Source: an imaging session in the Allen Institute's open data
# Somatostatin cells that idle through a visual task and come alive for a film

For an hour, a mouse watched flashing photographs and earned water by noticing when the picture changed. Twelve of the 13 somatostatin cells recorded in its primary visual cortex responded, but mostly with a small part of their range. Then, with the task over and the mouse sitting still, a film began. The same cells gave peak signals about six times as large, and three of them 25 to 33 times as large.

The weak task responses held a second surprise. Together they peaked on the second flash of a new picture, one flash after the event the mouse was meant to report, although about half of that step went with the mouse's own reaction. Both results would fit a form of inhibition that needs time to build up. One cell broke the pattern, responding strongly to single flashes and most strongly to the first.

## The cells and the experiment

Somatostatin (Sst) cells are inhibitory neurons that act mainly on the dendrites of excitatory pyramidal cells. Three things known from other work matter here. The excitatory synapses onto Sst cells facilitate, starting weak and strengthening during a train of spikes, so the inhibition arrives with a delay (Stachniak et al., 2023, Journal of Neuroscience, in touch cortex). Sst cells are inhibited by another class of interneuron, the VIP cells, which in this task are driven by novel pictures and suppressed by familiar ones (Garrett et al., 2020, eLife). And Sst cells in layer 4 of visual cortex respond more as a stimulus becomes familiar over days (Hayden et al., 2021, Journal of Neuroscience).

This session comes from one adult male mouse in the Allen Institute's Visual Behavior project. Its Sst cells carried the calcium indicator GCaMP6f and were imaged 31 times a second in one plane, 275 micrometres deep, around lower layer 2/3. Seven of the 13 look like cell bodies. The other six are faint or irregular and may be pieces of dendrite, although all are called cells below. Response sizes are rises in fluorescence above the surrounding tissue's glow, as a percentage of all the resting light at that spot. In dim cells most of that light is background, so the percentages compare stimuli within a cell better than they compare cells.

One of eight photographs appeared for 250 ms every 750 ms and repeated until it was swapped for another. A lick within 750 ms of the swap earned water. Occasionally a flash was left out. The mouse had trained on different pictures, and this was only its second session with these. Five minutes of grey screen came before and after the task, followed by ten showings of a 30-second film.

The mouse seldom ran, answered slowly, and cut short 384 of 666 trials by licking before any change. It earned a reward on only 53 of 242 changes (22%), but on another 61 it licked just too late. Within 1.5 seconds it answered 48% of real changes and 14% of 35 sham ones, so it noticed more than its score suggests. It stopped licking 51 minutes into the task.

## 1. The film drives cells that the pictures reach only weakly

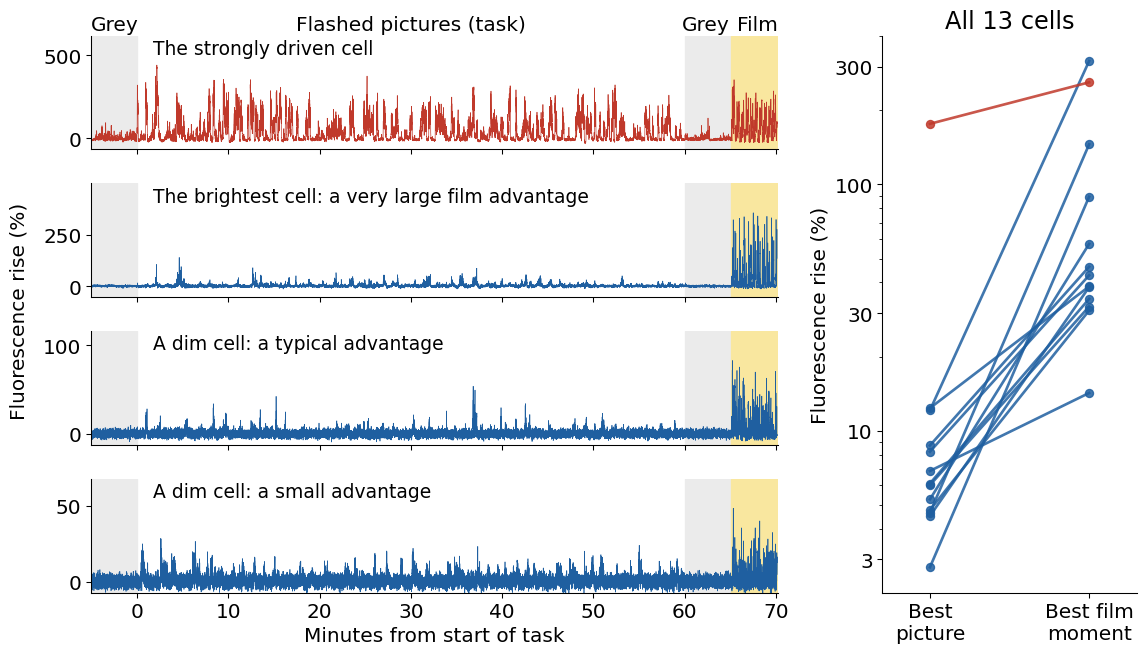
Every cell responded more to the film than to any picture. In the twelve quiet cells, the best picture raised fluorescence by 3 to 12%. The best moment of the film, chosen on half the showings and measured on the rest, raised it by 14 to 308%. Across all 13 cells the median advantage was 5.8-fold, and among the seven cell bodies it was 5.9-fold. The brightest cell went from 12% to 308%, so its quietness in the task was no failure of the indicator.

A film offers more scenes than eight pictures do, but a lucky best scene is not the explanation. In nine cells, the average over the entire film exceeded the peak response to the best picture. Content still mattered, since the whole population fell nearly silent in two passages of two to three seconds.

Much of the gap arises because the film's responses last longer and the repeated pictures adapt. The film's steepest rise, over an interval as short as a flash response, was 4.2 times larger than that response. Against each cell's strongest flash just after a change, the film's peak was 3.3 times larger. With both allowances together, the median advantage shrank to 1.7-fold and three cells lost it, while the three most extreme cells kept 7- to 20-fold. The indicator also exaggerates bursts, so the differences in firing may be smaller.

The animal's state explains little. The mouse ran for less than 1% of the film. The advantage was 5.7-fold at matched pupil size, and 7.4-fold against flashes shown after the mouse had given up licking. The cells stayed quiet through the preceding grey screen and came on within the first showing, which rules out slow drift.

A plausible mechanism is that a continuous scene keeps pyramidal cells firing long enough for their synapses onto Sst cells to facilitate, whereas a quarter-second flash ends too soon. Novelty could contribute, because the pictures were fairly new and VIP cells may have been holding the Sst cells down. If so, an hour of viewing did not lift the restraint: the twelve cells' responses were no larger in the last ten minutes than in the first ten. This session cannot separate motion, duration, contrast and familiarity.

## 2. One cell needs no film

During runs of its best picture, one cell's fluorescence peaked about 180% above rest. It produced a detectable calcium event on 86% of flashes of that picture and on 1% of flashes of its worst. The film drove it only 1.3 times harder, although one dim cell, at about twofold, was not far behind.

Its brightness exaggerates its lead over the others. Measured against each cell's own resting light, without the background, its best picture gave a rise of roughly 300% and a typical other cell's roughly 55%, a gap of about fivefold.

It was also the only cell with detectable activity to speak of on a blank screen, giving 96 events in about ten minutes of grey, against two from all the others combined. It supplied 91% of the summed size of detected events during the task but 38% during the film. Those shares miss small events in dim cells. With every cell scaled to its own resting light or its own film peak, it supplied just under 30% of the activity in the task and about 10% in the film.

So the balance among Sst cells depends on the stimulus. Flashes drove one cell disproportionately, and the film spread the activity more evenly. A plain average of this population's fluorescence during the task would mostly describe a single neuron.

The cell may simply sit nearer its firing threshold, as its spontaneous activity suggests. It might instead belong to a different Sst subtype, or be one of the fast-spiking cells that this genetic label occasionally includes (Hu et al., 2013, Frontiers in Neural Circuits). These are guesses from a sample of one.

## 3. Many cells answer a new picture best the second time

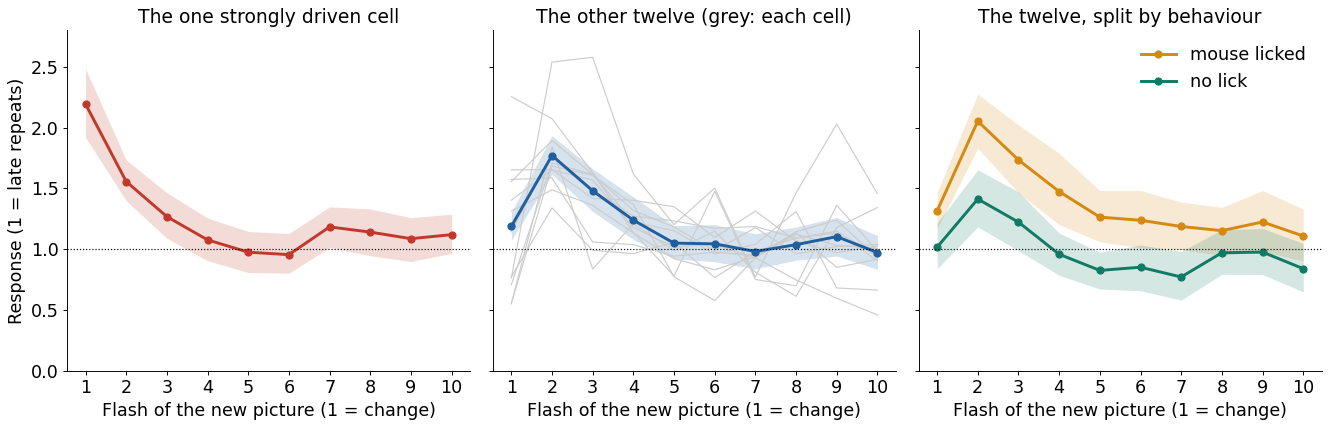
The figure follows responses to each cell's three preferred pictures across 246 changes, including a few with free rewards. Responses are corrected for brain movement and given relative to the settled response after many repeats. Shading shows 95% confidence intervals.

The strong cell adapted in the ordinary way. Its first response to a new picture was 2.2 times the settled level, or about 1.4 times after allowing for calcium left over from earlier flashes. It had settled by the fourth or fifth flash.

The other twelve averaged 1.2 times their settled level on the first flash, **1.8 on the second** and 1.5 on the third, and were back to normal by the fifth. Seven responded significantly more to the second flash than to the first, and five showed no clear difference. In five of the seven, the first response to a new picture averaged below the response to a much-repeated one. The differences between cells were stable across alternate changes (rank correlation 0.82).

Arousal is a serious rival, because the second flash arrives just as this slow mouse tends to lick and its pupil is widening fastest. The step from first to second flash was indeed larger when it licked, 0.74 of the settled response. An unprompted lick during an unchanging picture also raised the next response to 1.5 times normal.

However, a step of 0.40 remained on 113 changes with no lick (95% interval 0.17 to 0.60), and it was 0.36 on the 50 of those where the pupil did not widen. This remainder is fragile. It was 0.26 without the correction for brain movement, and 0.22 on the 82 changes with the least movement, neither clearly different from zero. The delayed peak therefore may have a modest visual component, which the animal's reaction roughly doubles.

Two circuit mechanisms would fit. The first flash may prime facilitating synapses, so that the second gets through before the pyramidal input has adapted. Or a change may briefly excite VIP cells, which mask the first Sst response. Leftover calcium could also make the indicator more sensitive on the second flash. The longer gap left by an omitted flash should let any priming fade, yet the next response was of normal size, though recovery from adaptation could have hidden a loss. A mixed population has precedent. During sustained high-contrast stimulation, Heintz and colleagues (2022, Nature Communications) found that 68% of Sst cells in visual cortex weakened and 32% strengthened.

## 4. Weak responses still distinguish pictures

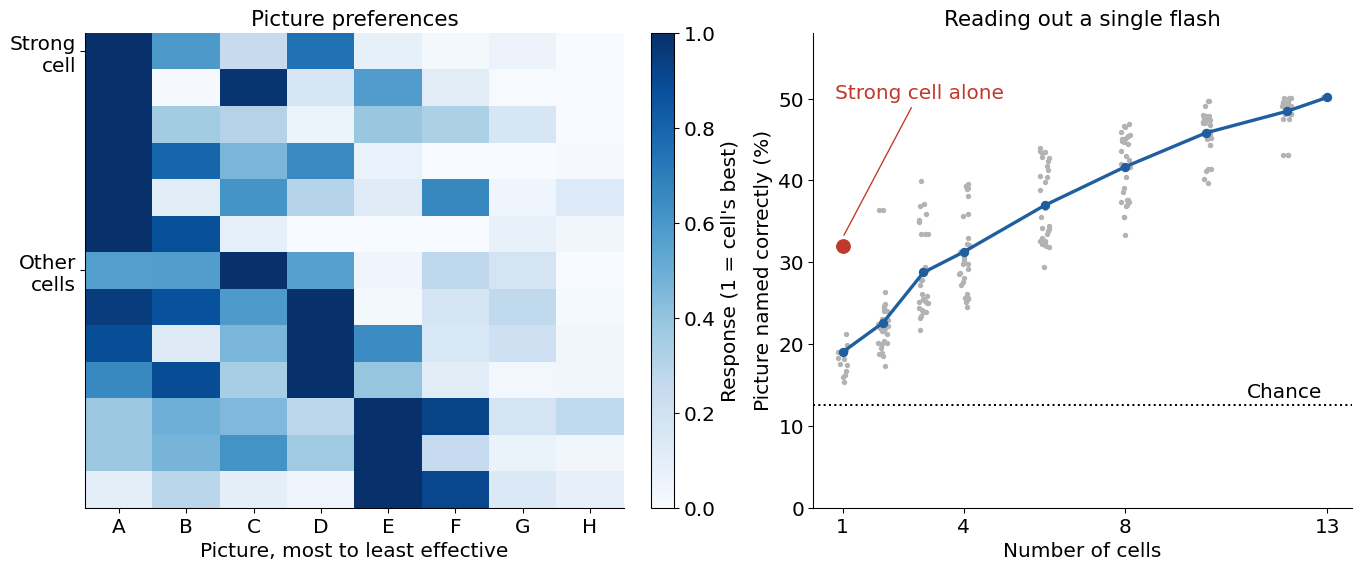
All 13 cells responded to the flashes, and all distinguished among the pictures better than in any of 1,000 shuffles. A typical cell gave more than half its best response to three of the eight. Preferences overlapped: six cells shared a favourite, and two pictures were poor for every cell, averaging 11% and 4% of the best response. Yet three cells preferred a picture that the strong cell nearly ignored.

From a single flash, a simple readout tested on held-out stretches of the session named the picture 19% of the time with one typical cell, where chance is 12.5%. It reached 31% with four cells, 42% with eight and 50% with all 13, and was still climbing. It did as well on the first flash of a new picture (55%), so it did not rely on calcium left from earlier repeats. The strong cell alone gave 32%, and the other twelve together 43%. For all its dominance in size, it held only part of the information. The cells signalled only modestly that a change had occurred, scoring 0.70 on a scale where 0.5 is chance and 1 is perfect.

These cells therefore do more than report overall activity. Each probably pools a biased sample of pyramidal cells, and the shared dislikes may reflect pictures with little contrast in the region of the screen that this patch of cortex sees.

## 5. Responses rise in a repeatable order

A trace of screen light reached the detector and confirmed the picture timing to within about 20 ms. The median cell reached a fifth of its peak 100 ms after picture onset, half at 145 ms, and its peak at 285 ms, just after the picture had gone. Half-rise times ranged from 120 to 200 ms, and the cells kept a similar order in separate halves of the data (rank correlation 0.67). These times include the indicator's lag, and no other cell class was recorded to show whether they are late.

The strong cell, at 140 ms, did not lead the others. Its own timing depended on the picture: about 120 ms for its favourite and 150 to 160 ms for the next two. Yet its fourth picture, which gave a quarter of the best response, was as fast as the favourite. Timing therefore probably reflects which inputs a picture engages, rather than their strength alone. Two cells far apart in the field also had a late peak for one particular picture, 445 ms after its onset, probably a response to its disappearance.

The cells showed no sign of expecting the rhythm. Across 172 omitted flashes, none increased its activity significantly, and fluorescence stayed flat or went on decaying. That differs from the ramping reported in VIP cells when a familiar picture is omitted.

## 6. During the film, the cells sometimes drop out together

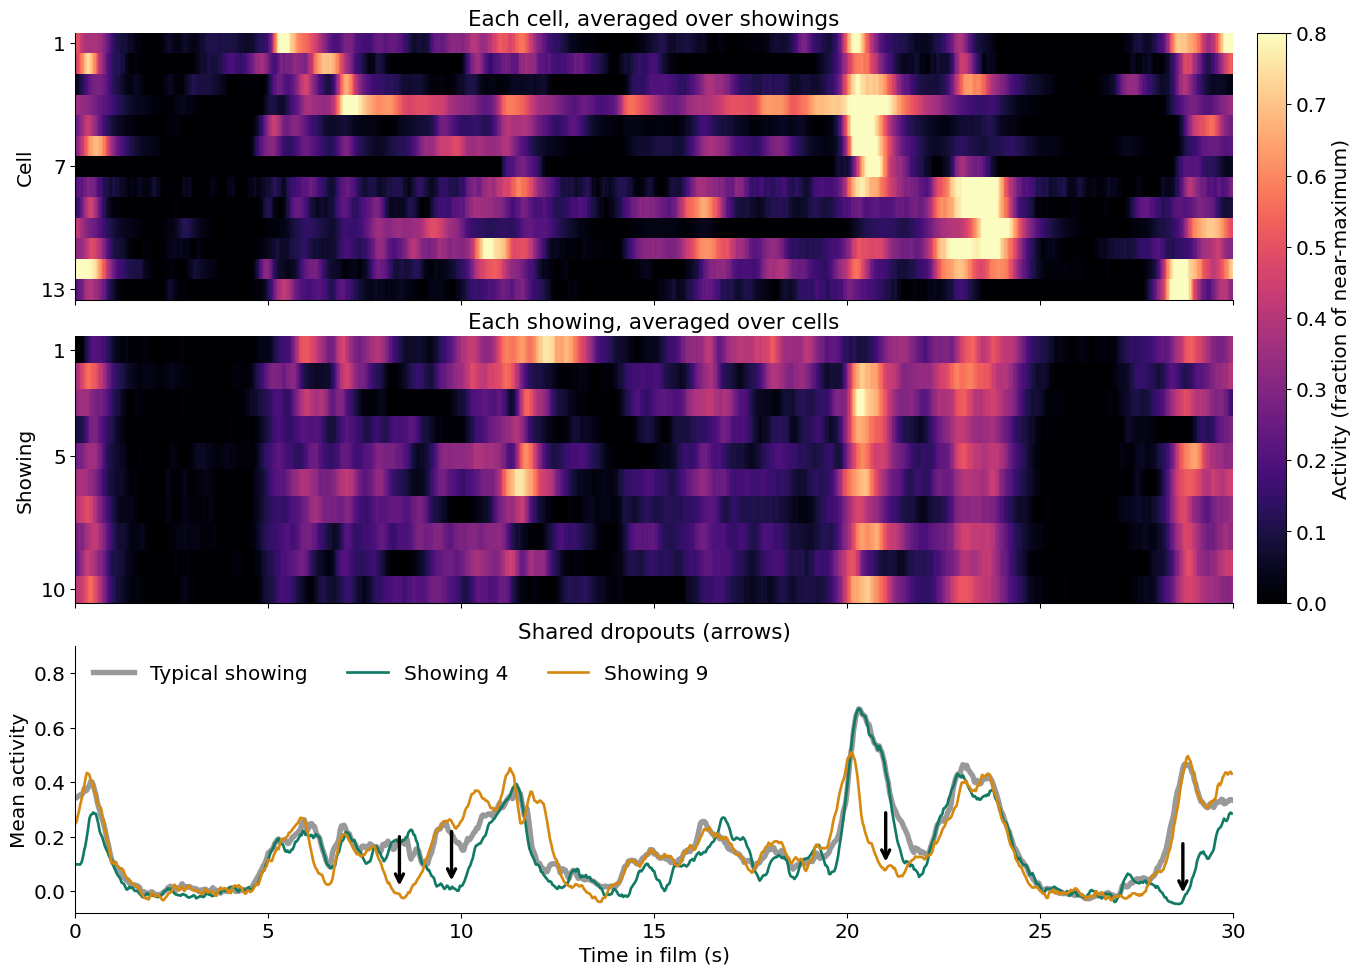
Each cell followed the film in its own repeatable way, with a median correlation of 0.67 between showings. Four cells were enough to identify which of the 30 seconds was playing 47% of the time, and all 13 managed 79%, against a chance level of 3%.

Their departures from that pattern were shared. All 78 pairs of cells fluctuated together from showing to showing, with a median correlation of 0.37, which vanished when different showings were paired. Twelve times in the last nine showings, the population fell below a third of its usual response for 0.3 to 1.5 seconds, never during a blink. Each time, 11 to 13 cells were below their usual level. Independently varying cells would have produced an average of 0.15 such episodes. There were also nine shared surges.

The dropouts clustered in one passage. Ten of the twelve began between about 6 and 12 seconds into the film, where the pupil was usually at its narrowest. There the population's time course correlated only 0.15 between showings, compared with 0.78 in a later passage. That contrast arises partly because the later passage has sharper peaks: the scatter between showings differed only 1.4-fold. The first showing, marked by a wide pupil and a shift of gaze, differed from the rest and is left out of these counts.

Pupil size, gaze, running and brain movement together explained 18% of the shared fluctuation and barely reduced the pairwise correlation, to 0.35. The likeliest source is a common input that briefly falters. One guess is the roughly 5 Hz rhythm that familiar visual stimuli can trigger in the cortex of awake mice (Gao et al., 2021, Journal of Neuroscience), but testing that would need electrical recording. Whatever the cause, the same scene probably meets strong dendritic inhibition on one viewing and very little on the next.

## 7. The cells give no clear warning of a lick

The early response to a change, 100 to 250 ms after onset, did not differ detectably whether the mouse went on to earn a reward or not. For matched pictures, 40 hits and 126 misses differed by −4% of the mean response, with an uncertainty of about 23 percentage points either way, so a modest effect could have been missed. No single cell differed, either then or just before the change. Counting the late licks as detections did not alter the population result. Picture identity was equally readable on hits and misses (58% and 56%).

The cells did appear to anticipate unprompted licks. In the 400 ms before 297 such bouts, eight brightened and two dimmed, by up to 4%. But the brain itself began to shift about 0.6 seconds before the tongue reached the spout, presumably as the mouse adjusted its posture. Each cell's change was predicted by how it brightened or dimmed during brain movements far from any lick (correlation 0.94 across cells). With movement accounted for, no cell showed a significant rise. The apparent anticipation is most likely cells sliding through the focal plane.

What survived came afterwards. Seven cells were more active about a second after the lick, as the pupil widened. This probably reflects arousal boosting their visual drive, much as running boosts Sst responses to large stimuli (Dipoppa et al., 2018, Neuron).

## What this suggests about the circuit

In this one patch of cortex in one mouse, most Sst cells were selective for pictures but used only a small part of their range during the task. They reached far higher levels during a continuous film. Their largest combined response to a new picture came about a second after it first appeared, helped by the animal's own reaction.

A reasonable interpretation is that a brief new stimulus passes through this circuit with only modest added dendritic inhibition, much of it from an occasional easily driven cell. Inhibition then grows if the stimulus persists, and briefly if it returns or rouses the animal. Pyramidal cells were not recorded, so that consequence remains a hypothesis. The firmer lesson is that an Sst cell that looks almost silent under flashed pictures can be among the most responsive during a film.

